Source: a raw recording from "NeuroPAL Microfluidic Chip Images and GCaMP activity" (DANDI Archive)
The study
The authors use NeuroPAL worms, whose colour code lets each neuron be identified in a separate still image, and ask how activity across the identified neurons of the brain represents chemical stimuli. Many animals were recorded, with stimulus order varying between them.

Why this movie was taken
It is one recording of that collection, not chosen for what it shows, and may be uneventful. The head of a young adult (strain OH16230), semi-immobilized in a microfluidic chip, is filmed by spinning-disk confocal. All neurons express nuclear GCaMP6s: round spots are nuclei, brighter when calcium rises. Fine specks behind the brain are probably autofluorescent gut granules. Pulses: 2,3-pentanedione (odour) 19.8-29.8 s, 2-butanone (odour) 79.8-89.8 s, 160 mM NaCl (salt) 139.8-149.8 s. One grey panel, 240 frames, 0-179.2 s, about 0.75 s apart, each averaging 3 volumes taken at 4 per second; an excerpt of the full recording. It is a maximum projection of 21 planes 1.5 µm apart, so nuclei at different depths can overlap. Pixels 0.267 µm; fixed contrast, gamma 0.7; motion and bleaching uncorrected. The view may be rotated or mirrored; no colour code or neuron names are shown.

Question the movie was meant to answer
Do any head neurons change calcium around each odour or salt pulse, which nuclei, when, and in what direction?

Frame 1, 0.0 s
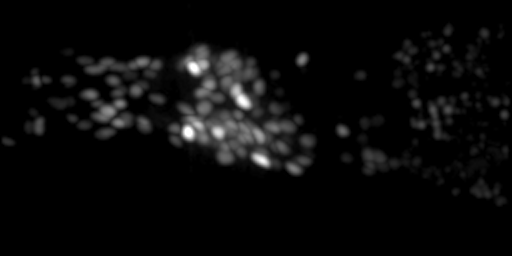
The brain of this young adult worm is at rest before any stimulus, with a few neurons already far brighter than the rest. The gut granules mark the posterior end, so the looser group of nuclei at the opposite end is probably the anterior ganglion plus some pharyngeal neurons. The dense cluster would then be the ganglia around and behind the nerve ring, whose synaptic neuropil stays dark because GCaMP6s is confined to nuclei.

In other work, amphid sensory neurons with cilia at the nose detect chemicals and pass signals to interneurons and then motor neurons, mostly through graded potentials. Calcium entering during depolarization reaches the nucleus, so its signal follows activity with some smoothing. Odour neurons such as AWA tend to rise at odour onset, AWC falls and rebounds at removal, and the left and right ASE neurons respond oppositely to salt steps. The two odours and the salt will probe such channels and their downstream partners.

Now, about five nuclei stand out: two at the front of the dense cluster on opposite sides, one mid-cluster beside a dimmer neighbour, one in the crowded band, and one toward its rear. They may be tonically active or simply express more sensor; one frame cannot distinguish these, or name the cells.

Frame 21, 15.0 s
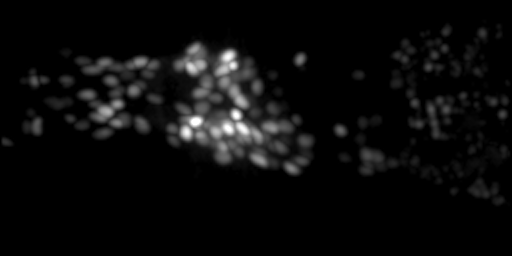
The brain switches activity state on its own, almost 5 s before the first odour, so this cannot be an odour response. Between 12.7 and 15.0 s at least six neurons gain calcium together: two or more near one lateral edge of the dense cluster, one small nucleus between its two halves, and three in the crowded band. Meanwhile the bright mid-cluster neuron and both front neurons dim, as does the rear one, which had already been fading slowly. Most nuclei of the anterior group hold steady, which argues against a focus or illumination shift, but three toward its rear lose about 13 to 22%, so they probably belong to the falling group. The fall also shows that those bright neurons were active, not merely rich in sensor.

In other work, opposing groups alternate this way as forward-active neurons such as AVB and RIB give way to reversal neurons such as AVA, AIB and RIM (PMC8570696); that is probably the switch here, though its direction is a guess. The small central neuron brightened gradually from about 7.5 s, so it may belong to a slow build-up before the abrupt transition.

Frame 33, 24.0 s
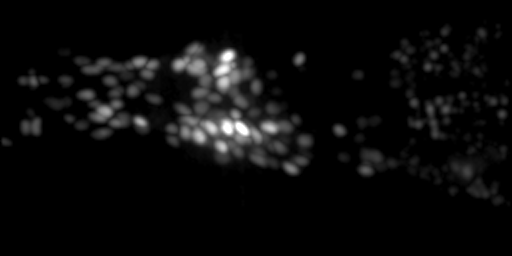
The 2,3-pentanedione pulse (19.8 s) reaches a brain still settling into its new state, yet several changes are locked to it. The clearest lies farthest forward: a pair of nose-tip nuclei, one on each side, rises together from 20.2 to 21.8 s, to about five and two and a half times baseline, and stays high at 24.0 s. The nuclei touching them stay constant, so a head or focus shift does not explain this. They are probably sensory neurons, or their close partners, detecting the odour or the flow switch.

A nucleus toward the front of the crowded band more than doubles by 21.0 s. One just inside the lateral-edge pair nearly triples and a band nucleus at the same level on the other side gains about a third, both peaking near 22 s; a left-right odour-on pair such as AWA, which attractive odours activate (PMC6894930), is a guess. A dim nucleus on the outer edge of the band instead loses about half its signal, as AWC-type neurons inhibited by odour would.

The state changes run alongside: the brightest band and lateral-edge neurons reached a plateau by about 18 s, both front neurons keep fading, and a rear anterior-group nucleus climbs gradually. The small central neuron is fading by 21.0 s and dim by 24.0 s, so its activity brackets the switch.

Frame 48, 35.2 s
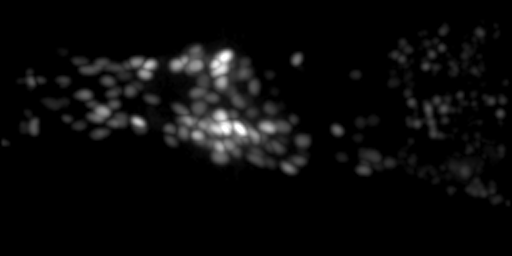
Odour removal at 29.8 s reverses the pulse-locked changes and recruits a new pair. Both nose-tip nuclei fall to baseline by about 33 s, the odour-on nuclei drop, and the outer-edge nucleus that 2,3-pentanedione had suppressed is back to its earlier level by about 32 s. Its release without overshoot suggests inhibition that lasted only while odour was present.

The off-response is sharp. One nucleus at the inner edge of the crowded band, distinct from the small central neuron, and one beside the bright lateral-edge pair both start rising at about 30.8 s and reach roughly three times their earlier level by 35.2 s. They lie on opposite sides at nearly the same level along the head, so they are probably a left-right pair. In other work, AWC and AWB calcium both rise on odour removal (PMC4577979); which pair this is remains a guess. Another nucleus near the outer edge of the band nearly doubles by 33.0 s and is already fading at 35.2 s.

Other changes are slower. The front band nuclei eased from about 22 s, suggesting adaptation, and the odour-linked one drops further once odour ends. A neighbour of the brightest band nucleus gained signal before removal, and two rear anterior-group nuclei rise gradually. The two brightest band neurons stay high, so the broad activity state persists.

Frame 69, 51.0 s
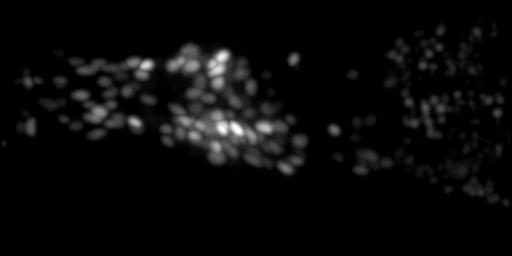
With no stimulus present, the brain keeps its broad activity state while the activity that followed odour removal subsides. The inner-edge neuron peaks near 37 s, then declines and has lost more than half of its gain by 51.0 s. Its lateral-edge counterpart stays high until about 47 s before dimming, so the two share a sharp onset but not a decay. A rise over several seconds and slower decay would suit an odour-off response, but one trial cannot exclude spontaneous activity. The neighbour of the brightest band nuclei also fades, while those two neurons stay high, so the local decline is not simply bleaching.

The front band cell that touches the bright front neuron brightens from about 36 s, stays high through 45.7 s and falls steeply by 51.0 s. It is the nucleus that flared at 13.5 to 20 s during the first switch, and it is distinct from the band nucleus that rose with the odour. Firing both before any stimulus and well after one, it is probably network-driven.

At the rear of the anterior group, one neuron gains slightly as its neighbour fades, so the two are not active together.

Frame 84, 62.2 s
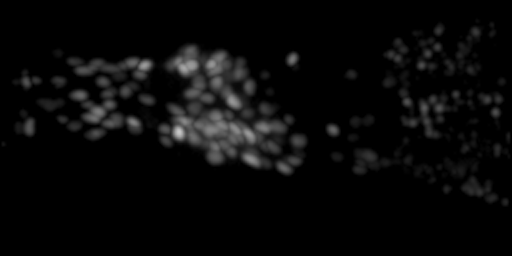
The brain ends its broad activity state with no stimulus present, 32 s after the odour ended and 18 s before the next pulse, and another group takes over. The two brightest crowded-band neurons and the lateral-edge pair weaken together from about 54.7 s, fall faster from 58.5 s, and blend into their neighbours by 62.2 s. Only then do others gain calcium: between 60.0 and 62.2 s, one front neuron on each side of the dense cluster, a mid-cluster neuron and one toward the rear of the band brighten.

Their positions match neurons bright at the start that dimmed at the first switch, so the brain is probably returning to its initial state. If the reversal reading is right, reversal drive wanes and forward-run neurons are released from inhibition, but this remains a guess.

The two rear anterior-group nuclei also fade, suggesting that their slow rise around the odour was at least partly state-linked. Gut granules hold steady, arguing against a focus shift.

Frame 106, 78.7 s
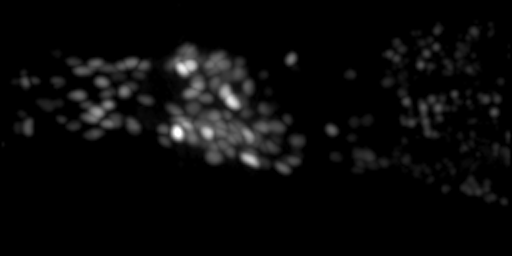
The brain settles back into its opening activity state, still without a stimulus, and the same set of about five bright neurons is restored. This strengthens the idea of one recurring network state. The recruitment is staggered. The front neuron on each side, the mid-cluster neuron and the rear band neuron climb steeply by 65.2 s and are near plateau by 67.5 s. A band neuron behind one front cell then emerges around 67.5 s and rises until about 73.5 s. The mid-cluster neuron's neighbour climbs more slowly through 78.7 s, as does the cell touching the opposite front neuron.

The near-synchronous first group probably shares a common drive or electrical coupling, while the later cells may receive weaker or slower input. By 78.7 s, the mid-cluster and rear band neurons have slipped slightly from their peaks, perhaps through adaptation. The two rear anterior-group neurons fade further, again in step with the old state ending.

The 2-butanone pulse, due at 79.8 s, will therefore meet a different network state from the first odour, complicating direct comparison.

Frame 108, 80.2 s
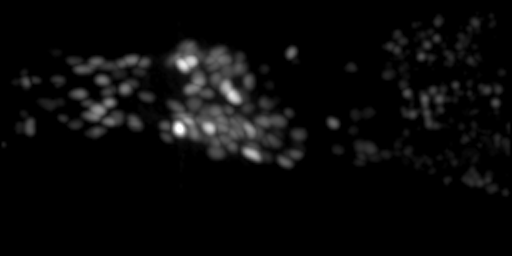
The brain holds the activity state it re-entered about 15 s earlier, and only hints of a response to 2-butanone are present. The pulse began at 79.8 s, so only about 0.4 s of odour is covered, and delivery to the nose, sensory transduction and calcium entry into the nucleus probably all add delay. The nose-tip pair is barely above baseline and the outer-edge band nucleus that the first odour suppressed is dimmer, but motion at this moment makes both uncertain. Both front neurons, the mid-cluster pair and the rear band neuron stay bright, while the previously active band and lateral-edge cells stay low.

What does change is the worm's posture: between 79.5 and 80.2 s the dense cluster shifts sideways by about 1 µm and the gut by about 2 µm, while the anterior ganglion moves only about 0.3 µm. The worm may be flexing its partly restrained body, or the switch in flow may be pushing it; the timing near the pulse does not separate these. Motion smears the nuclei at 79.5 s, so the rear band neuron's brief dimming, largely reversed by 80.2 s, is not a calcium fall.

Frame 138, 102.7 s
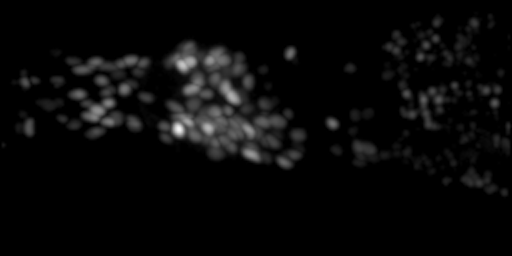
The brain responds to 2-butanone without leaving its activity state: the front and mid-cluster neurons stay bright apart from a slow decline, so these changes are cleaner than those around the first odour. Both nose-tip nuclei rise at 81.0 s, peak near 83 s at about ten and four and a half times baseline, sag through the pulse and return to baseline by about 93 s. The body stays displaced after they fall, so movement does not account for them.

The odour-on nuclei of the first pulse respond again: the one inside the lateral edge and, weakly, its band counterpart peak at 81 to 82 s. The band cell just behind the bright front neuron doubles and outlasts the odour. The outer-edge band nucleus is suppressed again, to about 40% of its level, but stays low after removal this time, as if butanone inhibition clears more slowly.

Odour removal recruits the same inner-edge and lateral-edge nuclei as before, from about 90.8 s, peaking near 94.5 s. Two trials make spontaneous activity unlikely; an AWC- or AWB-type off-response is a guess. The mid-band nucleus's neighbour starts rising by 87.7 s, before removal, so is not purely an off-response. The cell touching the front neuron flares at 93 to 100 s, again probably through the network.

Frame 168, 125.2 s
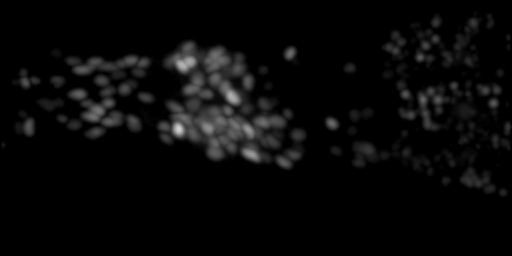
The brain makes a brief, complete excursion into the opposing activity state and returns, with no stimulus present: it begins about 20 s after 2-butanone ended and is over before the salt pulse, so it is probably spontaneous. One lateral-edge neuron leads at 110.2 s, with the small central neuron slightly raised. By 114.0 s, two more lateral-edge neurons, two crowded-band neurons and the central neuron are bright, while the front, mid-cluster and rear band neurons dim. The nose-tip pair does not rise, so its earlier increases were not a by-product of this state.

The active set falls steeply by 121.5 s, and the opposing neurons recover by 125.2 s. This tight alternation supports mutual inhibition between the groups. Under the reversal reading, still a guess, this would be a short reversal command, against roughly 45 s for the first. The central neuron now stays active throughout, so it is not purely transitional as suggested earlier.

The front band cell touching the front neuron peaks late, at about 117.7 s, and drops as the state ends. It is the cell that flared at the first switch and after both odours, separate from the odour-on nuclei, so its bursts follow network state. The outer-edge nucleus suppressed by 2-butanone regains most of its signal only now.

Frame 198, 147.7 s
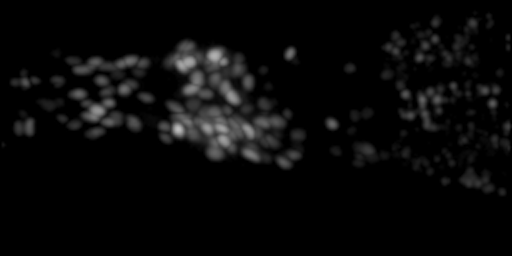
The brain answers the salt pulse (139.8 s) sharply, with its activity state unchanged at first. Both nose-tip nuclei rise from 141.0 s, to about six and three times baseline. Having now risen with all three pulses, and never between them, they probably respond to several chemicals or to the flow switch, which nudges the head by 0.1 to 0.2 µm each time. A lateral-edge neuron and a crowded-band neuron, on opposite sides at similar levels along the head, start at the same moment, reach nearly three times baseline, and ease by 147.7 s with salt still present. The band cell is the one that rose briefly when 2,3-pentanedione ended.

In other work, ASEL responds to rising salt and ASER to falling salt, while few animals' ASH cells respond at 100 to 200 mM (PMC8429449), so a matched pair fits neither simply; names remain guesses. The odour-on pair stays flat, and a nucleus between the cluster's halves loses about a third of its signal.

From about 146 s a second process begins. A small lateral-edge cell, the one that led the excursion near 110 s, and a mid-band nucleus start to climb while the front and mid-cluster neurons decline faster. The small central neuron stays dim, but a state change may be starting.

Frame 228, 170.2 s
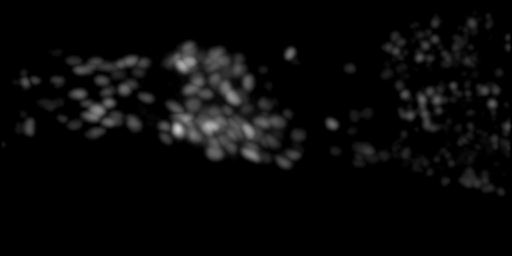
The salt response ends while the brain is already passing into something like the opposing activity state. That passage begins before salt is removed at 149.8 s: two crowded-band neurons and a lateral-edge neighbour climb from about 148 s and peak at 151 to 152 s, as the front and mid-cluster neurons dip. Removal therefore did not trigger it. Salt itself may have started a short reversal command after several seconds, but the spontaneous excursion near 114 s means coincidence is possible.

The two nose-tip nuclei, the large lateral-edge responder and its crowded-band counterpart all fall steeply after 150 s and are near baseline by about 155 s, which supports stimulus-timed responses. The inner-edge and lateral-edge pair that fired when each odour ended shows no comparable rise, so its off-response is not a general reaction to flow switching. The small lateral-edge cell stays high until about 154 s, outlasting its larger neighbour, in keeping with its lead role in this state.

By 159.0 s the active set has faded and the dipped neurons are recovering, reaching a plateau by about 162.7 s. The central neuron shows no clear rise, so this state only partly repeats the earlier one.

A mid-band nucleus, or an overlapping pair, brightens from about 166.5 s, too late to be a direct salt-off response and probably network-driven.

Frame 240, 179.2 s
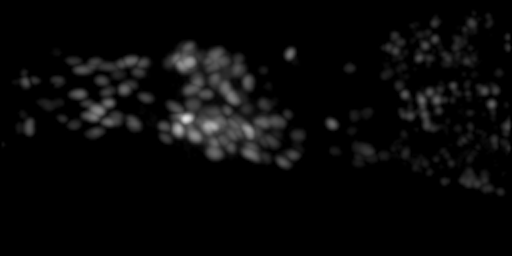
The brain stays in its opening activity state, about 20 to 30 s after salt ended, but one neuron departs from it with no stimulus present. This front band cell, touching the bright front neuron on its inner side, is only slightly raised at 173.2 s, climbs from 174.7 s, and becomes the brightest nucleus by 177.7–179.2 s. Meanwhile the front neuron declines gradually, and the next cell behind it gains slightly. The opposite front, mid-cluster and rear band neurons slip a little, and the lateral-edge cells stay low, so this is not a full state switch, although the movie ends too soon to exclude the start of one.

The rise is probably network-driven. The same nucleus flared at the first switch, after each odour and late in the excursion near 118 s, with no fixed relation to any pulse, and it is separate from the odour-on nuclei. In other work, head motor neurons such as SMDD and SMDV form their own activity clusters, apart from the sensory ON and OFF cells (PMC13661047); such a cell would suit these bursts, but identity here is a guess. The mid-band signal that rose from 166.5 s persists, then eases slightly by 179.2 s.

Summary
This brain behaves as two opposing groups of neurons that take turns being active, with stimulus-timed changes added on top. About five neurons, at the front, middle and rear of the dense cluster, are active at 0 s. Between 12.7 and 15.0 s, before any stimulus, they dim as crowded-band and lateral-edge neurons rise. That second state lasts through the 2,3-pentanedione pulse and collapses at 58.5–62.2 s; the opening set is restored by 78.7 s. The 2-butanone pulse leaves this state in place. A brief spontaneous excursion into the opposing state occurs at about 110–121 s, and a partial one begins during the salt pulse, at about 146–148 s, and fades by 159 s. Throughout, a nose-tip pair rises with every pulse. By 179.2 s one front band neuron, which bursts repeatedly without fixed relation to the pulses, is the brightest. In other worms such alternation reflects forward-run and reversal commands; that is probably true here, but neither identities nor movement were measured.

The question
Yes, though each stimulus came once and names are unknown. One nucleus on each side of the nose tip rises within about 1 s of all three pulses (about 5 and 2.5 times baseline with 2,3-pentanedione, 10 and 4.5 with 2-butanone, 6 and 3 with salt) and returns to baseline 3–5 s after each ends. With both odours, a nucleus inside the lateral edge rises nearly threefold at onset, with a weaker counterpart in the band, while a nucleus on the outer edge of the band falls by half or more; it recovers at once after 2,3-pentanedione but only by about 120 s after 2-butanone. When each odour ends, an inner-edge and a lateral-edge nucleus, probably a left-right pair, rise two- to fourfold from 30.8 and 90.8 s; after salt they do not. Salt raises a lateral-edge and a crowded-band neuron nearly threefold from 141.0 s, and they fall after 150 s. The state switch confounds slower changes around the first odour.

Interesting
1. The nose-tip pair rises with every pulse and never between them, while the nuclei touching it stay flat. It may be broadly chemosensory, or sense the flow switch, which slightly nudges the head; other nose neurons such as OLQ and CEP respond to touch (PMC3145979). In another worm, given salt first, a similarly placed pair rose with that pulse but not clearly with the later odours. Confident of the response, unsure of its cause. Test: buffer-to-buffer switches, NeuroPAL identification and touch-receptor mutants.

2. Each odour drives an on pair, a suppressed nucleus and an off pair. AWA, AWC or AWB could supply such signals: AWA and AWC sense 2,3-pentanedione, and the AWC-ON cell senses 2-butanone (PMC8045692). Confident of the timing, unsure of identity. Test: NeuroPAL identification, repeated pulses and silencing AWA or AWC.

3. The opposing state lasted about 45 s the first time but about 10 s near 114 s, and a partial one without the small central neuron began about 6 s into salt. Mutual inhibition with variable dwell times could explain this, and salt may bring a switch forward, or this may be coincidence. Low confidence in a salt effect. Test: many salt pulses delivered in each state against sham switches, and silencing identified members such as AVA or RIM.

